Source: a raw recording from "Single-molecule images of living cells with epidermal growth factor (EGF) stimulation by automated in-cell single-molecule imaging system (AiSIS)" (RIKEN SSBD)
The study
An automated microscope finds, focuses and films living CHO-K1 (Chinese hamster ovary) cells in a 96-well plate, one movie per well. In the group's paper on this system, the cells were serum-starved, expressed human EGF receptor fused to GFP (EGFR-GFP), and received EGF (up to 60 nM) or mock solution from a robot.

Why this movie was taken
It is one field, from well F6 (inferred from the file name), of a plate-wide series made to collect single-molecule movies automatically; 33 wells are available. Its EGF dose or mock treatment and the time since addition are unknown; no addition is recorded during the movie. Grey is EGFR-GFP (inferred) in the basal plasma membrane, seen by TIRF with 488 nm light. A spot may be one receptor, a cluster or unresolved neighbours. Single panel, 512 x 512 pixels, 0.072 µm per pixel (37 µm across); 100 consecutive frames, 33 ms apart, 0 to 3.3 s. The 8-bit scaling prevents brightness comparison between movies and may clip the brightest spots. Frames were lightly smoothed, with one fixed contrast, no time binning and no photobleaching correction.

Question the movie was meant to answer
How are EGFR-GFP spots distributed in the basal membrane, and how do their positions and brightness behave over 3.3 s?

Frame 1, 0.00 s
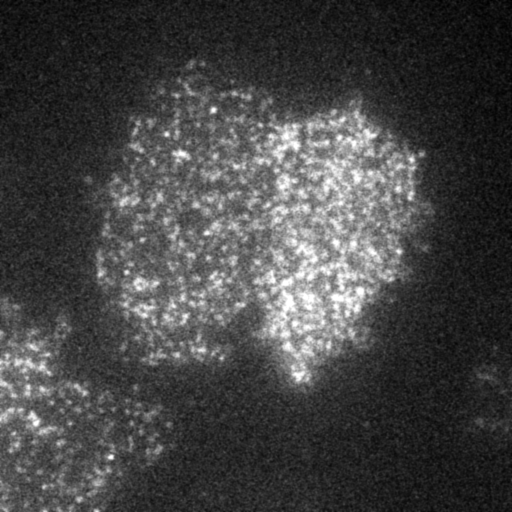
EGFR is a single-pass receptor tyrosine kinase that diffuses in the plasma membrane. In other work, EGF binding shifts it toward dimers and larger clusters, switches on kinase activity through an asymmetric dimer, slows its movement and leads to endocytosis. CHO cells have been chosen as a host because they lack EGFR of their own [PMC3440385], so nearly all the receptor here should be the GFP fusion. TIRF shows only the receptors in or very near the membrane facing the glass, and 3.3 s at 33 ms per frame is suited to diffusion, brief confinement and photobleaching rather than to downstream signalling.

The receptors already form a dense punctate array across the attached membrane. Two apparently touching cells differ: one carries separable puncta with darker membrane between them, while its neighbour gives about 1.5 times the signal and is so crowded that spots merge over a raised haze. Unequal expression is the likely cause, though closer adhesion or overlap of the cells could contribute. A third cell is sparse over most of its area but denser in its upper lobe, and may be two cells. A few puncta stand out as much brighter and could be clusters, endocytic structures or chance neighbours. Because unstimulated EGFR also forms spots, this pattern cannot tell us whether EGF is bound.

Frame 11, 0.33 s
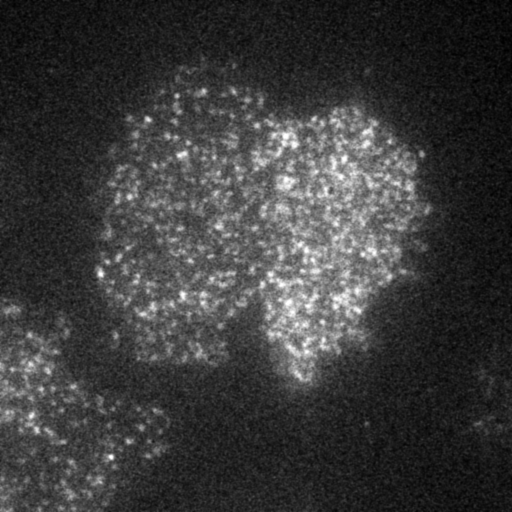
EGFR-GFP is redistributing within the basal membrane while the cells themselves stay put. Over 0.33 s the outlines and the expression difference between the two touching cells hold, yet most puncta in the sparser cell can no longer be matched to their starting positions. This fits lateral diffusion: the spot pattern loses its likeness to itself at roughly the rate expected for 0.1 µm²/s, averaged over mobile and held receptors, and 0.11 µm²/s was measured for EGFR-eGFP in unstimulated CHO cells [PMC6650801]. At 0.1-0.3 µm²/s a receptor would move 0.4-0.6 µm in this time, comparable to the spacing between spots. Blinking, bleaching and chance overlap also reshuffle the pattern, especially in the crowded cell.

A minority behaves differently. A bright spot in the upper part of the sparser cell and another in the third cell stay almost in place. The former alternates between elongated and compact, so it probably holds several receptors, perhaps confined or in a coated pit. Another very bright punctum in the sparser cell lost more than half its brightness within about 0.1 s, but a weaker spot shone at the same place at 0.17-0.27 s, so blinking, or receptors returning to one site, is as likely as a cluster dispersing. All three cells dim by about 15%, most likely by photobleaching.

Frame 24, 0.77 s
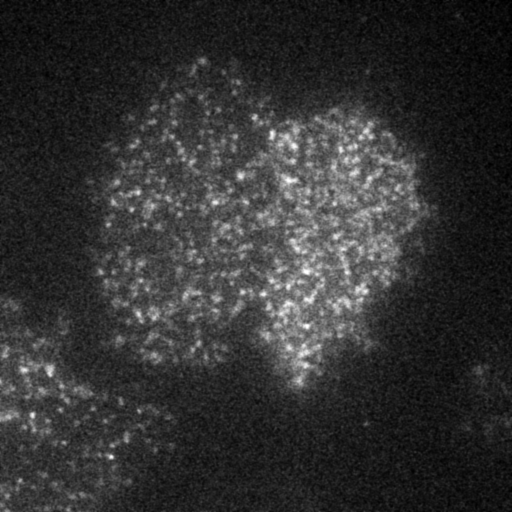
EGFR-GFP lines up along the border between the touching cells while receptors elsewhere keep mixing by lateral diffusion. From about 0.43 s a strand descends from the crowded cell's upper edge toward the sparser cell, and by 0.57-0.63 s its fainter part reaches about 4.5 µm. A new bright punctum forms at its far end around 0.53-0.63 s and has since stayed in place, while most of the strand has faded by 0.70 s. Receptors diffusing at the assumed rate could not travel that length so quickly, so nearby receptors probably filled a membrane edge, fold or thin protrusion, or that membrane came closer to the glass.

Most puncta in the sparser cell have rearranged again, yet a faint isolated spot on the bare glass between cells has not moved, so receptor motion rather than stage drift explains the change. The bright spot I followed in the upper sparser cell stayed put until about 0.53 s, then faded into weaker puncta; dispersal, bleaching or movement out of the evanescent field could each explain this. The third cell's bright spot and a patch just inside the crowded cell persist throughout, though the patch became less round. These could be coated pits or membrane domains, but without a second marker that is a guess.

The crowded cell's haze has dimmed further with no retraction of its edge, consistent with bleaching.

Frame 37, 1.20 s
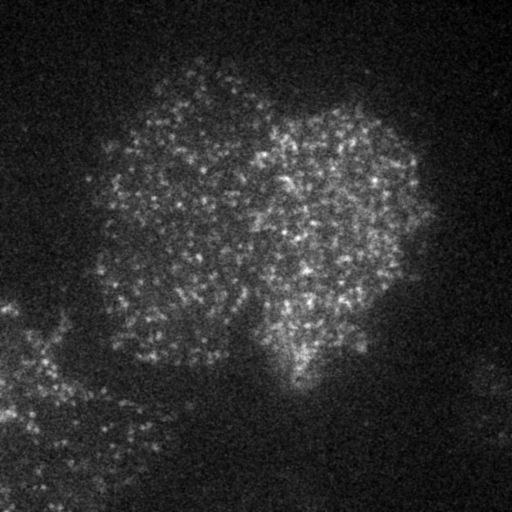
EGFR-GFP goes on exchanging positions across the basal membrane, while the sites that hold receptors turn over at different rates. Most puncta in the sparser cell have again lost their match, although the cell outlines hold and the faint spot on bare glass stays in place. Some fainter sites in all three cells have meanwhile held to within about 0.2 µm since near the start, far longer than free diffusion would allow.

The third cell's compact bright spot stayed put until 1.13 s and was gone by about 1.17-1.20 s. It had kept its brightness, apart from brief dips, while the cell around it lost about half its signal. Such an abrupt loss from full brightness suits bleaching or blinking of a few GFPs, or rapid escape, better than gradual internalisation.

The border punctum that formed around 0.6 s had weakened by about 1.00 s, when a small group of spots appeared nearer the crowded cell, on the course of the earlier border strand, and then remained. This suggests that the feature outlasts the receptors lighting any one stretch of it, though no transfer between the two sites can be traced. The patch just inside the crowded cell persists but is now more arc-like, and a short faint line of receptors shows below it at 1.13-1.20 s.

Continued dimming within stable outlines still favours bleaching, and nothing here reveals EGF binding.

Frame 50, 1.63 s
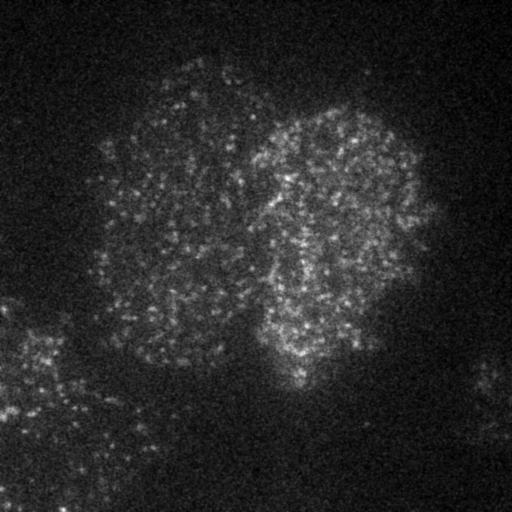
EGFR-GFP has lined up along a second course at the border between the touching cells, while most receptors elsewhere keep mixing. A strand about 3 µm long, visible from about 1.50 s and clearer by 1.57-1.63 s, runs from near the persistent patch in the crowded cell down toward the sparser one. Part of its lower half had already shown as a faint line at 1.30 s, so the feature probably existed before receptors lit it fully. With the diffusion coefficient assumed earlier, a receptor would cover only about 0.2-0.3 µm in 0.1 s, so one receptor did not travel its length. Receptors already nearby probably gathered along a membrane edge, fold or thin protrusion, or that membrane moved closer to the glass. Chance alignment of spots is unlikely, since the strand stands out in successive frames far above lines laid at random across the sparser cell.

The persistent patch became compact again by 1.27 s, so its arc shape was temporary and weak evidence for a fold by itself. The nearby border group, on the course of the first strand, also persists, briefly elongating at 1.27 s and then weakening. Outlines hold as the sparser cell dims to about half its starting signal, consistent with bleaching.

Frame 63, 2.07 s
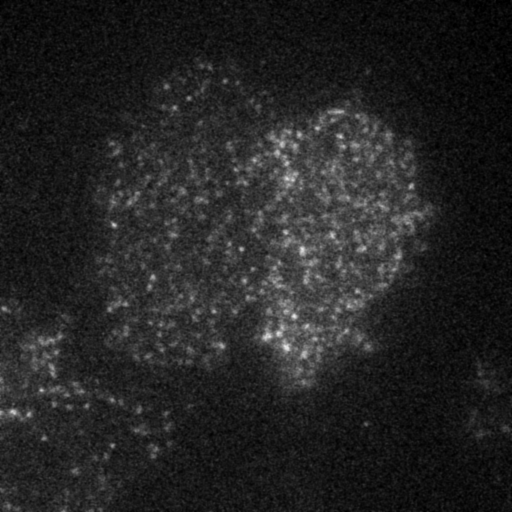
EGFR-GFP is leaving the border strand while brief holding sites form elsewhere. The strand's brightest stretch fades by about 1.70-1.77 s, but a faint track survives to about 2.00 s and is barely discernible at 2.07 s. Losing signal along most of its length without any sliding fits receptors dispersing or bleaching, or a thin membrane edge lifting from the glass. The persistence of the track favours a real membrane feature over chance alignment. The patch beside it in the crowded cell persists, though it has loosened into several puncta.

In the sparser cell, a punctum near the border stays within about 0.2 µm from 1.70 to 2.07 s. Free diffusion at the assumed rate would typically carry it 0.4-0.7 µm, so it is probably confined. A bright site low in the crowded cell also holds from about 1.77 s. Cytoskeletal corrals, clustering or coated pits could explain either. Most surrounding receptors keep mixing, and the fixed spot on bare glass still rules out drift.

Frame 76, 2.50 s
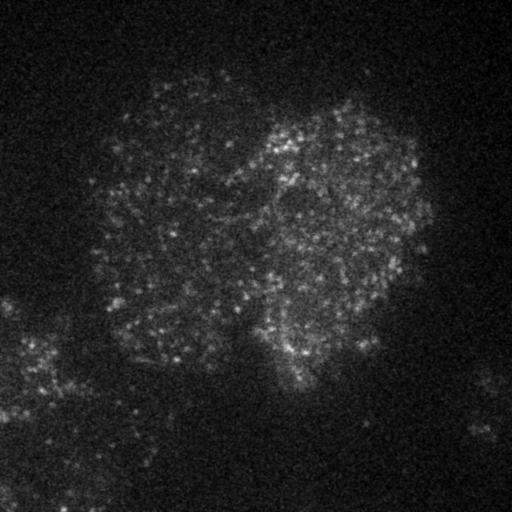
EGFR-GFP is lining up again along the border, now on two main tracks. One, from about 2.13 s to the current frame, runs 4-5 µm from the bright group at the crowded cell's upper edge into the sparser cell's territory, along the course of the strand seen at 0.43-0.67 s. The other descends from the persistent patch roughly along the 1.5 s strand's course, clearest at 2.43 s and already fading; from its lower part a thinner, faint line curves well into the sparser cell's territory at about 2.40-2.50 s. Both courses have now returned, which strengthens the case for lasting membrane edges, folds or protrusions that receptors fill intermittently or that move in and out of the evanescent field. It also makes bleaching alone an unlikely reason for the earlier fading.

Holding sites keep turning over. The patch tightened into a short bright bar at 2.27-2.37 s, then loosened. The confined punctum in the sparser cell cannot be followed beyond about 2.20 s, whereas the low site in the crowded cell remains, now for about 0.7 s. At the sparser cell's outer edge, a punctum flared at 2.37 s and then broadened, through chance overlap or brief clustering, and at 2.40-2.43 s puncta briefly outlined the cell's lower lobe, perhaps its adhesion rim or a fold. Elsewhere mixing and dimming continue.

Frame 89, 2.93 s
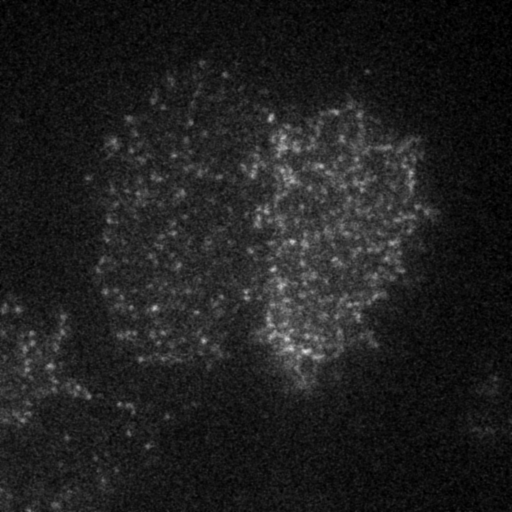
EGFR-GFP is withdrawing from the tracks that reached into the sparser cell's territory and is left mainly in short groups at the border. The upper track loses its far end after about 2.57 s, leaving a small group near the crowded cell by 2.80 s. Along the lower course a faint line extends outward at 2.73 s and is gone by 2.80 s, while a short bar remains beside the border and loosens by 2.93 s. Dispersal or bleaching could contribute, but such abrupt, segment-wide changes also fit thin membrane moving in and out of the evanescent field or pulling back, which these frames cannot separate. At 2.63-2.70 s receptors also gather into a bright bar at the crowded cell's lower tip, and by 2.93 s they form short rows along parts of that cell's outer edge and the sparser cell's lower edge.

The spot on bare glass between the cells, steady in place and brightness until 2.50 s, is lost by 2.57 s. That is how a single GFP, or very few, would bleach; a second glass spot beside the crowded cell stays fixed, so nothing has drifted.

The persistent patch has opened into scattered puncta, whereas the low site in the crowded cell has now held for about 1.2 s. It is not the longest-lived: a few fainter sites in the crowded cell have stayed within about 0.2 µm for more than 2 s. Elsewhere receptors keep mixing.

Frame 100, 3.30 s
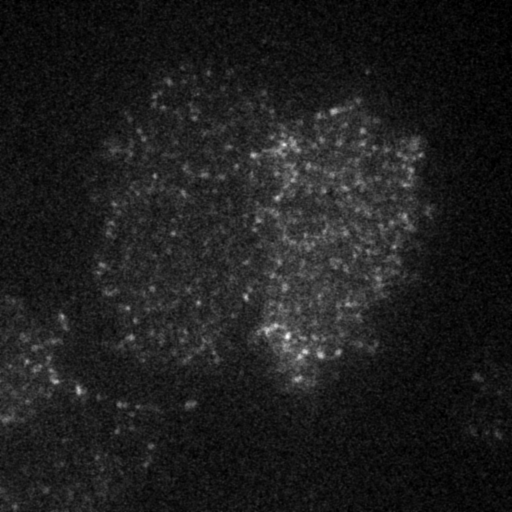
EGFR-GFP is again filling narrow membrane features at the cell margins. Between 3.00 and 3.23 s, a row of puncta about 3-4 µm long reaches into the sparser cell's territory, while receptors bead the earlier diagonal course below the persistent patch. Both are fragmentary by 3.30 s. This recurrence supports a lasting edge, fold or protrusion with changing receptor occupancy or height above the glass. Receptors also line the crowded cell's upper rim from about 3.17 s and extend beyond the third cell, probably along a thin process or a faint neighbour's edge.

The group at the crowded cell's upper border tightens at 3.07-3.23 s, then spreads. In the sparser cell, a border punctum stays within about 0.2 µm throughout, suggesting confinement, while most other spots remix.

Over the movie, EGFR-GFP combines a mobile majority, sites that hold it from a few tenths of a second to more than 2 s, and intermittently occupied margins. All three cells have dimmed in parallel to about 35-38% of their starting signal within stable outlines, which fits bleaching, and none of this establishes EGF binding.

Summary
EGFR is a receptor tyrosine kinase that diffuses in the plasma membrane, and here its GFP fusion reports receptors at or near the glass-facing surface of CHO-K1 cells. At 0.00 s they form dense puncta, more crowded in one of two touching cells, which gives about 1.5 times the signal, probably through unequal expression. Most puncta in the sparser cell lose their match within 0.33 s, at a rate that fits lateral diffusion near 0.1 µm²/s, while cell outlines stay fixed. Spots on bare glass do not move; one vanishes between 2.50 and 2.57 s, as a single GFP, or very few, would bleach.

A minority is held: a spot in the upper sparser cell until about 0.53 s, one in the third cell until 1.13 s, a site low in the crowded cell from about 1.77 to 2.93 s, and some fainter sites for more than 2 s. Receptors line narrow tracks at the cell border at 0.43-0.67, 1.50-1.77, 2.13-2.57 and 3.00-3.23 s, probably along membrane edges, folds or protrusions. Signal halves by about 1.6 s and falls to about 35-38% by 3.30 s in all three cells, most simply by photobleaching. Nothing shows EGF binding, activation or endocytosis.

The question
The movie answers this partly. The distribution is clear: puncta cover the basal membrane with unequal density between cells (0.00 s), and they also form rows at borders and rims (0.57, 1.63, 2.50, 3.30 s). Position is answered mostly qualitatively: most spots rearrange between sampled frames (0.00 versus 0.33 s), while others stay within about 0.2 µm for a few tenths of a second to over 2 s, far more often than chance overlap predicts. Brightness falls overall (0.00 versus 3.30 s), and individual spots flare, fade, return or vanish, one within about 0.07 s at 1.13-1.20 s. Crowding prevents reliable single-molecule tracks, especially in the denser cell, so the diffusion coefficients of separate mobile and held populations, receptor number per spot and any EGF effect remain unresolved.

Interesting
1. Border tracks recur along similar courses: an upper one at 0.43-0.67 and 2.13-2.57 s, and a lower one at 1.50-1.77, 2.43 and 3.00-3.23 s. One cell may extend a thin fold or protrusion over or under its neighbour, moving in and out of the evanescent field. I am moderately confident that a membrane structure exists, but not which cell owns it. A second-colour membrane dye, with different dyes in the two cells, would test this.

2. The margins dim less than the interiors: signal 1-2 µm inside the cell edges rises from about 0.67 to 0.80 of the interior value by 3.30 s. Unbleached receptors may enter from the upper membrane as basal ones bleach. This is tentative, since ruffles or light scattered beyond the evanescent field would look similar; faster bleaching at the centre of the beam is less likely, because the third cell at the corner dims as much as the others. Radial intensity profiles at several laser powers would test it.

3. Holding sites last from a few tenths of a second to over 2 s. They could be coated pits, cytoskeletal corrals or clusters; in other cells, immobile EGFR episodes average about one second and gather in coated pits even without ligand [PMC4648588]. The longest-lived sites may be refilled as receptors bleach or leave. I am fairly sure some spots are confined, but not why. Sparse labelling with a clathrin marker, actin disruption, and known EGF and mock wells would separate these.

